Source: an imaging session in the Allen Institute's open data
# Cells in a thin sheet of visual cortex answer fast motion while much of the column quietens

When stripes swept across the screen at 375 degrees per second, most of the neurons recorded in this mouse's primary visual cortex did less than they did in front of plain grey. Estimated firing across the recorded column fell by almost half. But between about 200 and 240 µm deep, one neuron in eight gave its strongest responses to just these speeds. Forty micrometres higher or lower, such cells were rare, although a second, more sluggish group lay deeper still.

This sheet stood apart in other ways too. Its fast cells were the first to react when a pattern appeared. Its cells distinguished opposite directions of slow motion far better than those above or below. And on a plain grey screen, its fast cells led brief bursts of activity as the mouse picked up speed. In this one column, what the cells did changed sharply within a few tens of micrometres of depth.

## The circuit and the experiment

Primary visual cortex receives signals from the eye through the thalamus. Thalamic axons end most densely in layer 4 and the bottom of layer 3, which excite the layers above and below. Inhibitory interneurons limit activity at each step.

The mouse was a five-month-old male whose excitatory and inhibitory neurons both made a calcium indicator, jGCaMP8s, concentrated in the cell body. A two-photon microscope followed 2,293 neurons for about an hour, in eight stacked planes 400 µm wide and 36 to 321 µm deep. Response sizes below are percentage changes in fluorescence. "Firing" is an estimate derived from that fluorescence.

The top plane had the sparse cells of layer 1. The bottom plane had larger cell bodies (185 µm² in cross-section, against 131–141 µm² in the five planes above), as expected on entering layer 5. That would put the sheet near the top of layer 4 and the 281 µm plane in lower layer 4. These layer names are inferences, and the stated depths are shallow for them. The sheet could also be layer 4 itself.

The mouse had no task. It watched 1,093 gratings drifting in eight directions, each for two seconds, with one second of grey between. Blocks that varied contrast (5–80%, at 1 Hz) alternated with blocks that varied drift rate (1–15 Hz, at 80% contrast). The stripes always repeated every 25 degrees, so a preference for fast motion cannot be told from one for fast flicker. Twenty-seven blank trials served as the grey reference, and six minutes of grey came halfway through. The logged stimulus times ran one second late, as both the neurons and the mouse's running showed, and times here allow for this.

The mouse ran for 98% of the session, at a median 27 cm/s, covering nearly a kilometre. Everything below therefore describes a cortex in a steadily active animal. Its overall preferences were ordinary: 63% of cells were reproducibly excited by a high-contrast grating, and 1 Hz was the most common favourite (44% of those cells).

## 1. Most fast cells occupy a narrow range of depths

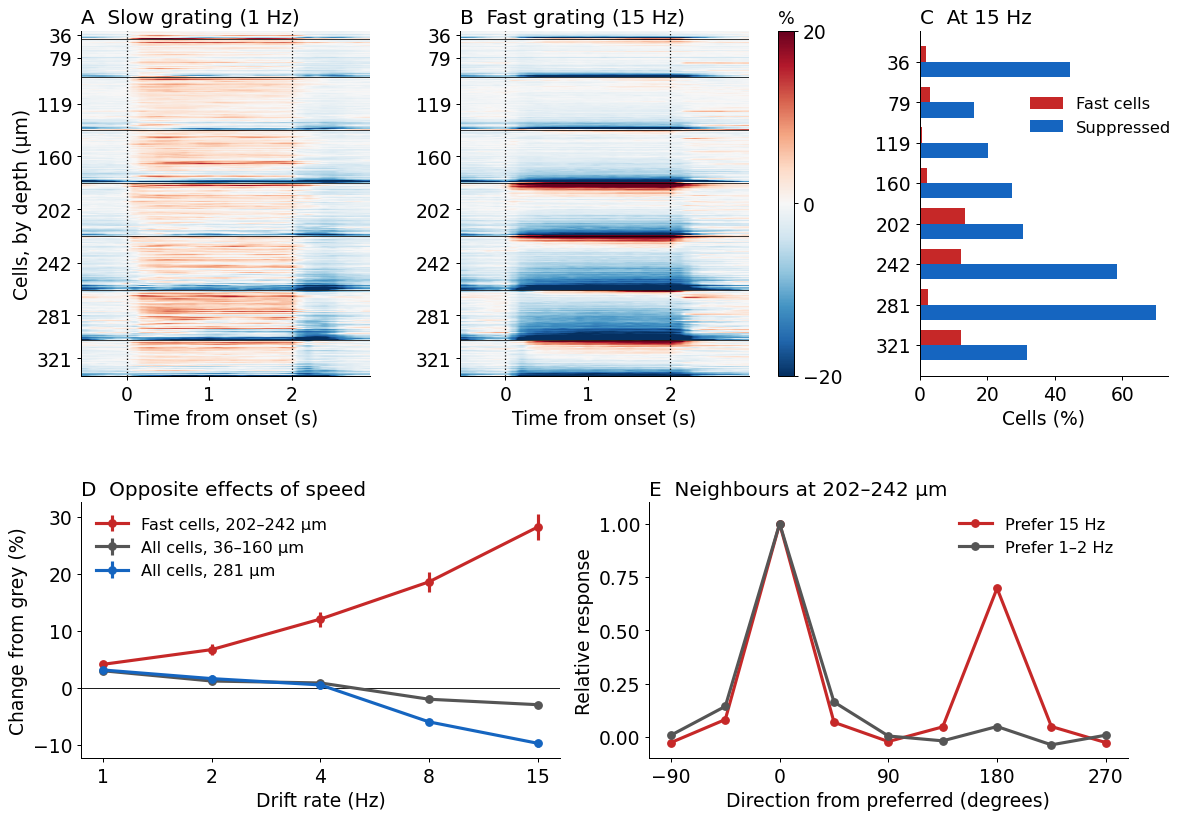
*A and B show every cell, ordered within each plane by its 15 Hz response in separate trials. Red is more activity than on grey, blue is less. C–E summarise depth, drift rate and direction.*

Call a neuron a fast cell if 15 Hz gratings, averaged over directions, excited it clearly more than both grey and 1 Hz gratings. Fast cells made up 13% of the two planes at 202 and 242 µm (91 of 714). They made up 2% of the four planes above (20 of 1,009) and 2% of the plane below (8 of 333). They were common again at 321 µm (12%, 29 of 237), but this group behaved differently, as its timing will show.

The sheet's fast cells responded with 4% at 1 Hz, 12% at 4 Hz and 28% at 15 Hz. Their response was still climbing at the highest rate tested. They were scattered among slower neighbours, with no detectable clustering across the field.

The preference was stable. At least 99% of the sheet's fast cells picked out in one block still preferred 15 Hz to 1 Hz in the other, about half an hour away. Shuffled trials produced at most one fast cell. The sheet remained whether the glow of surrounding tissue was left in or fully subtracted, and the mouse ran equally fast during 1 Hz and 15 Hz gratings.

Fast-spiking interneurons might seem the obvious identity for these cells, but those are usually broadly tuned for orientation. The typical fast cell in the sheet gave no response at all to stripes at right angles to its preferred ones. My guess is that most are excitatory cells fed by a rapid class of thalamic axon that ends at this depth. It would be a loose counterpart of the primate arrangement, in which the fast magnocellular pathway ends in the upper part of layer 4C.

## 2. The same sheet is the most selective for direction

For a 1 Hz grating, the typical responsive cell in the sheet gave only 7% as much to the reverse direction as to its preferred one. The corresponding values were 44% in the planes above, 42% at 281 µm and 63% at 321 µm. Put another way, 75% of 401 responsive cells in the sheet favoured one direction by more than three to one, against 38% above, 42% just below and 26% at the bottom. Preferences were chosen and measured on separate trials, and the difference held for weak and strong responders alike.

The sheet also carried the best information about faint motion. At 5% contrast, 200 cells from either of its planes identified which of eight directions was shown on 87–89% of test trials. The same number from other planes managed 56–73%.

Speed eroded this selectivity. Cells in the sheet that preferred 15 Hz responded 70% as strongly to the reverse direction (panel E). Yet at 1 Hz the fast cells were selective like their neighbours, with a reverse response of 13%. They keep the orientation of fast stripes while losing much of the direction. The screen drew only four frames per cycle at 15 Hz, which may contribute, but their reverse response had already reached 57% at 8 Hz.

A standard account builds direction selectivity from two inputs offset in space, one slower than the other. If the slower input cannot follow 15 Hz, the cell would keep responding but lose its bias, as seen here. Inheritance from the thalamus is also possible. Zhuang and colleagues (2021, Cell Reports) found that motion- and direction-sensitive thalamic axons branch densely in the middle layers, which they placed 150–250 µm deep. This session cannot separate the two routes.

## 3. Fast motion suppresses much of the column

Slow, high-contrast gratings raised total firing to 136% of its level on grey. At 8 Hz firing fell to 66%, and at 15 Hz to 55%. The fastest grating significantly suppressed 37% of all cells, including 45% of those in the sheet itself.

Suppression was most widespread directly beneath the sheet. At 281 µm, 70% of cells were suppressed and firing fell to 26% of the grey level. That plane's average activity was lower on every one of the 107 fast trials than on any blank trial, whatever the direction. Even with the surrounding glow fully subtracted, 51% of its cells remained suppressed. The upper planes lost firing too, down to 36% at 160 µm and 25% in sparse layer 1. Only at 202 and 321 µm did the excited cells make up for the rest.

The 281 µm plane stood out partly because it had the most to lose. On grey its cells fired 2.4 times as much as those in the upper planes. Among the quarter of all cells most active on grey, suppression was common throughout: 60% above the sheet, 74% within it, 75% at 281 µm and 51% at the bottom.

Suppression needs ongoing activity to act on, and grey is not an absence of input. In running mice, a grey screen sustains rhythmic thalamic drive that is strongest in layer 4 (Saleem and colleagues, 2017, Neuron). Rapid flicker, meanwhile, entrains fast-spiking interneurons better than excitatory cells, though mainly at rates above those used here (Schneider and colleagues, 2023, Cell Reports). One possible mechanism is that fast gratings keep driving inhibition after most excitatory cells can no longer follow them. A fall in their thalamic input would look much the same.

It is tempting to think that the fast cells themselves shut down the cells below, but the evidence is inconclusive. On trials when the fast cells responded more strongly, the suppressed cells were more active, not less (correlation +0.49). That reflects fluctuations shared by the whole column, and the relation beneath them was uncertain (between about +0.1 and −0.4). The fast cells may contribute, or the two effects may be parallel consequences of one input.

## 4. The sheet's fast cells respond first

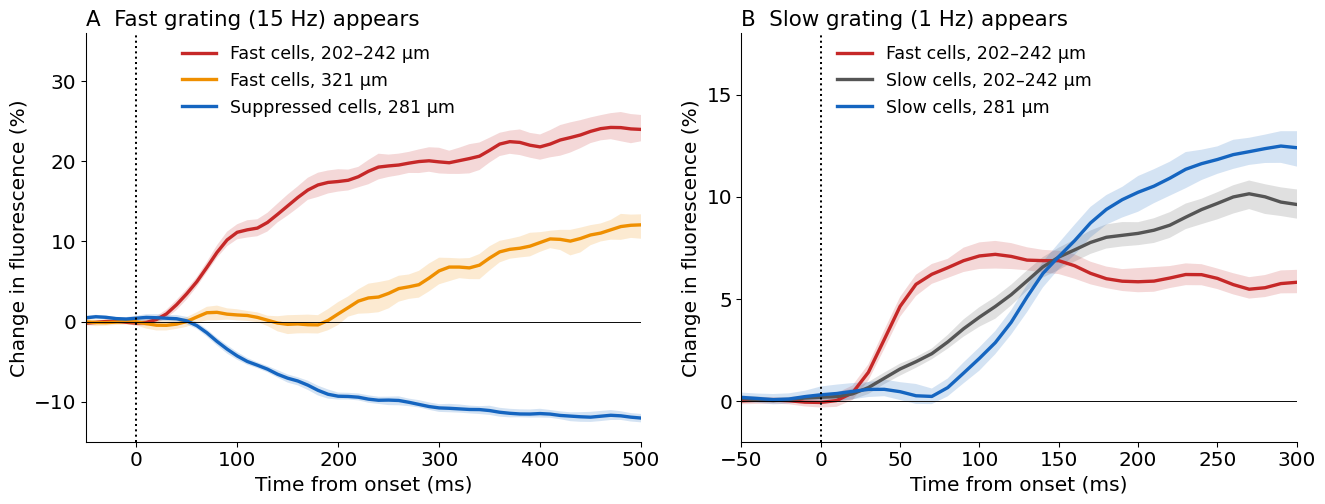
*Group averages at grating onset, with 95% intervals. Slow cells are those excited by 1 Hz gratings and preferring them to 15 Hz.*

When a 15 Hz grating appeared, the sheet's fast cells rose by 2% within about 39 ms. Suppressed cells at 281 µm had fallen by the same amount at 76 ms. Suppressed cells within the sheet followed at 103 ms, and those in the upper planes at 131 ms. Larger changes cross such a threshold sooner, but times to half of the early response gave the same order. Each cell was sampled only every 93 ms, so these times come from pooling many trials. Their differences are more certain than their absolute values, which are very short and may be off by a screen frame or two (17 ms each).

The fast cells led even for a stimulus they did not prefer. With 1 Hz gratings they reached half of their early response at 40 ms. Slow cells in the same planes took 105 ms, no sooner than those in the upper planes (103 ms), and those at 281 µm took 132 ms. That plane was thus the last to be excited, which is unexpected if it is part of the input layer.

At 15 Hz, the fast cells at 321 µm were anything but quick. They stayed near baseline for almost 200 ms. The typical one reached half of its sustained response at about 420 ms, against 140 ms in the sheet. Preferring fast motion and responding quickly are therefore separate properties. The timing of the sheet's fast cells fits direct thalamic drive. The deep cells probably depend on input that builds up within the cortex, or must wait for an early wave of inhibition to fade.

## 5. Slow gratings leave a lull, and fast ones release a few cells

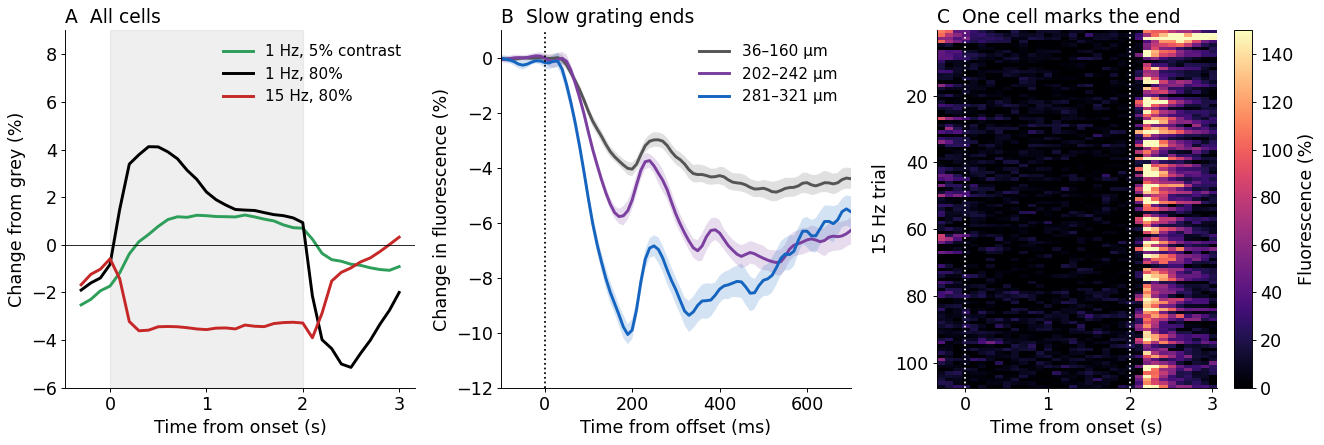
*A, the column's mean activity, with the grating period shaded. B, the fall and brief rebound after a slow grating. C, one neuron at 281 µm on all 15 Hz trials.*

When a strong 1 Hz grating vanished, activity dropped below the grey level. Between 0.3 and 0.8 seconds later, firing was 57% of that on blank trials. The undershoot in fluorescence was larger than the preceding response, and it had not fully recovered when the next grating arrived.

The fall had a consistent shape. Activity reached a trough 190 ms after the grating ended, rebounded to a small peak at 240 ms, then sank again. This sequence recurred in all four blocks, in upper, middle and deep cells.

Fatigue of the cells that had just fired cannot be the whole explanation. Even after directions that did not drive them, cells fell below their grey level, by 6.6% in the three deepest planes and about 2% in the upper ones. The drop was similar whether the mouse sped up or slowed down. Recent history did matter: the identical grating left firing at 45% of the grey level in blocks of mostly weaker gratings, but 69% in blocks where all were strong. Adaptation in a shared input, or lingering inhibition, could produce such a lull. The rebound might be a thalamic burst or simply a late response to the pattern's disappearance. Nothing here tests that.

The session's oddest cells did the reverse. Seventeen neurons gave little or no response during a 15 Hz grating, most dipping below their grey level, and then fired strongly when it stopped. Their average after-response grew with drift rate, from almost nothing after 1 Hz to 17% after 4 Hz and 50% after 15 Hz. Only one cell in the column behaved comparably after 1 Hz gratings.

One neuron at 281 µm marked the end of the fast grating on 106 of 107 trials. During 2 Hz gratings it was an ordinary tuned cell, but its after-response followed every direction. Release from broadly tuned inhibition would explain this, and would fit the idea that fast gratings actively hold cells down.

## 6. On a grey screen, fast cells lead brief bursts

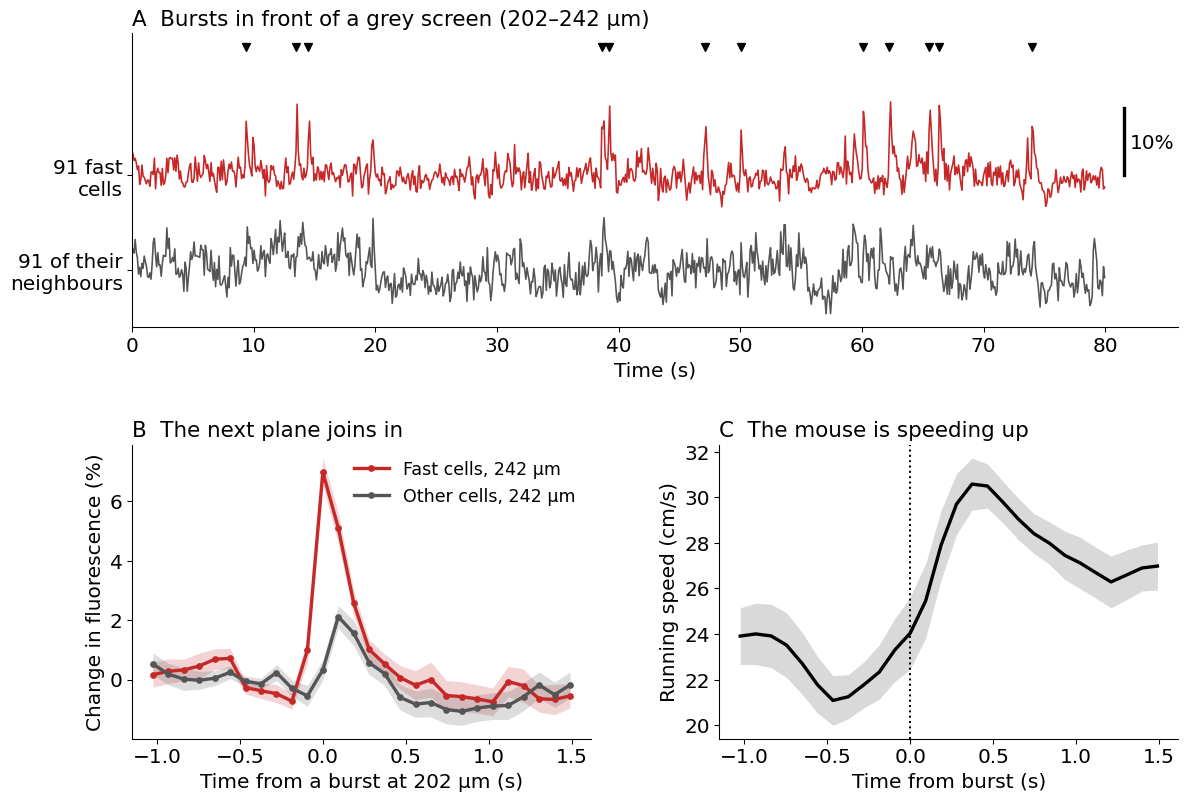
*A, 80 seconds of grey, with bursts marked. B, bursts identified in one plane and measured in the next. C, running speed around the bursts.*

During the six minutes of grey, the sheet's fast cells produced 48 brief, joint bursts, about eight a minute. Chance coincidence among them would give at most one. The bursts stood out because these cells were otherwise quiet, firing about 40% as much as their neighbours, whose restless activity often swung as high.

When bursts were identified from the 202 µm plane alone, fast cells at 242 µm peaked at 7% and other cells in that plane at 2%. With the planes swapped, the gap was smaller (7.6% against 4.5%). The fast cells led their neighbours by roughly 30–70 ms, much as they did at the onset of a grating. The bursts were not theirs alone: about 300 cells across the column reliably brightened, and only about 35 of these were the sheet's fast cells.

The bursts were tied to movement. On average, running speed climbed from 21 cm/s just before a burst to 31 cm/s just after, and the mouse was accelerating in 37 of the 48, though most accelerations brought no burst. Displacement of the brain is an unlikely cause. The signals rose sharply and decayed like calcium transients, and only about 40 cells dimmed.

The bursts were not replays of the fast grating. Their pattern across cells resembled the 15 Hz response only weakly (correlation at most 0.24 in any plane). Just one of the 29 deep fast cells took part.

My guess is that the bursts mark rapid eye movements. These sweep the visual scene across the retina at hundreds of degrees per second. They also activate visual cortex on a grey screen, through a non-visual input from the pulvinar nucleus of the thalamus (Miura and Scanziani, 2022, Nature). No eye record was available, so blinks or a signal related to the stride remain possible.

More generally, cells that shared a stimulus preference shared a little of their activity on grey. Pairs with very similar tuning correlated at 0.065, against 0.015 for unrelated pairs. This agrees with the known tendency of similar cells to connect (Ding and colleagues, 2025, Nature), although common input would do the same.

## 7. At low contrast, the upper layers favour front-to-back motion

The planes above the sheet had a bias of their own. At 5–10% contrast, they responded with 2.5% to roughly front-to-back motion and 0.9% to the reverse, assuming that directions were labelled as in earlier Allen Institute work. The bias appeared in both contrast blocks, with no difference in running between the two directions. It was weaker at high contrast (3.2% against 2.2%) and weaker in the four lower planes (1.2% against 0.8%). Cells in the top plane responded better, on average, to 10% contrast than to 80%.

Millman and colleagues (2020, eLife) described this bias in upper-layer pyramidal cells and in VIP interneurons, which release other cells from inhibition. The same circuit is probably at work here, favouring the direction in which the world moves past a running mouse.

## What remains open

One column in one running mouse shows a narrow band of cells that signal direction sharply and include most of the fast-motion specialists, which respond earliest. The cells directly beneath are the most active on grey, are excited later and are suppressed by the same fast motion. Whether this band is simply layer 4, a distinct cell type, the target of a distinct thalamic pathway, or a feature that appears only during running is unknown. The molecular identity of the fast cells, and a record of the eye during their bursts, would be the most telling next measurements.

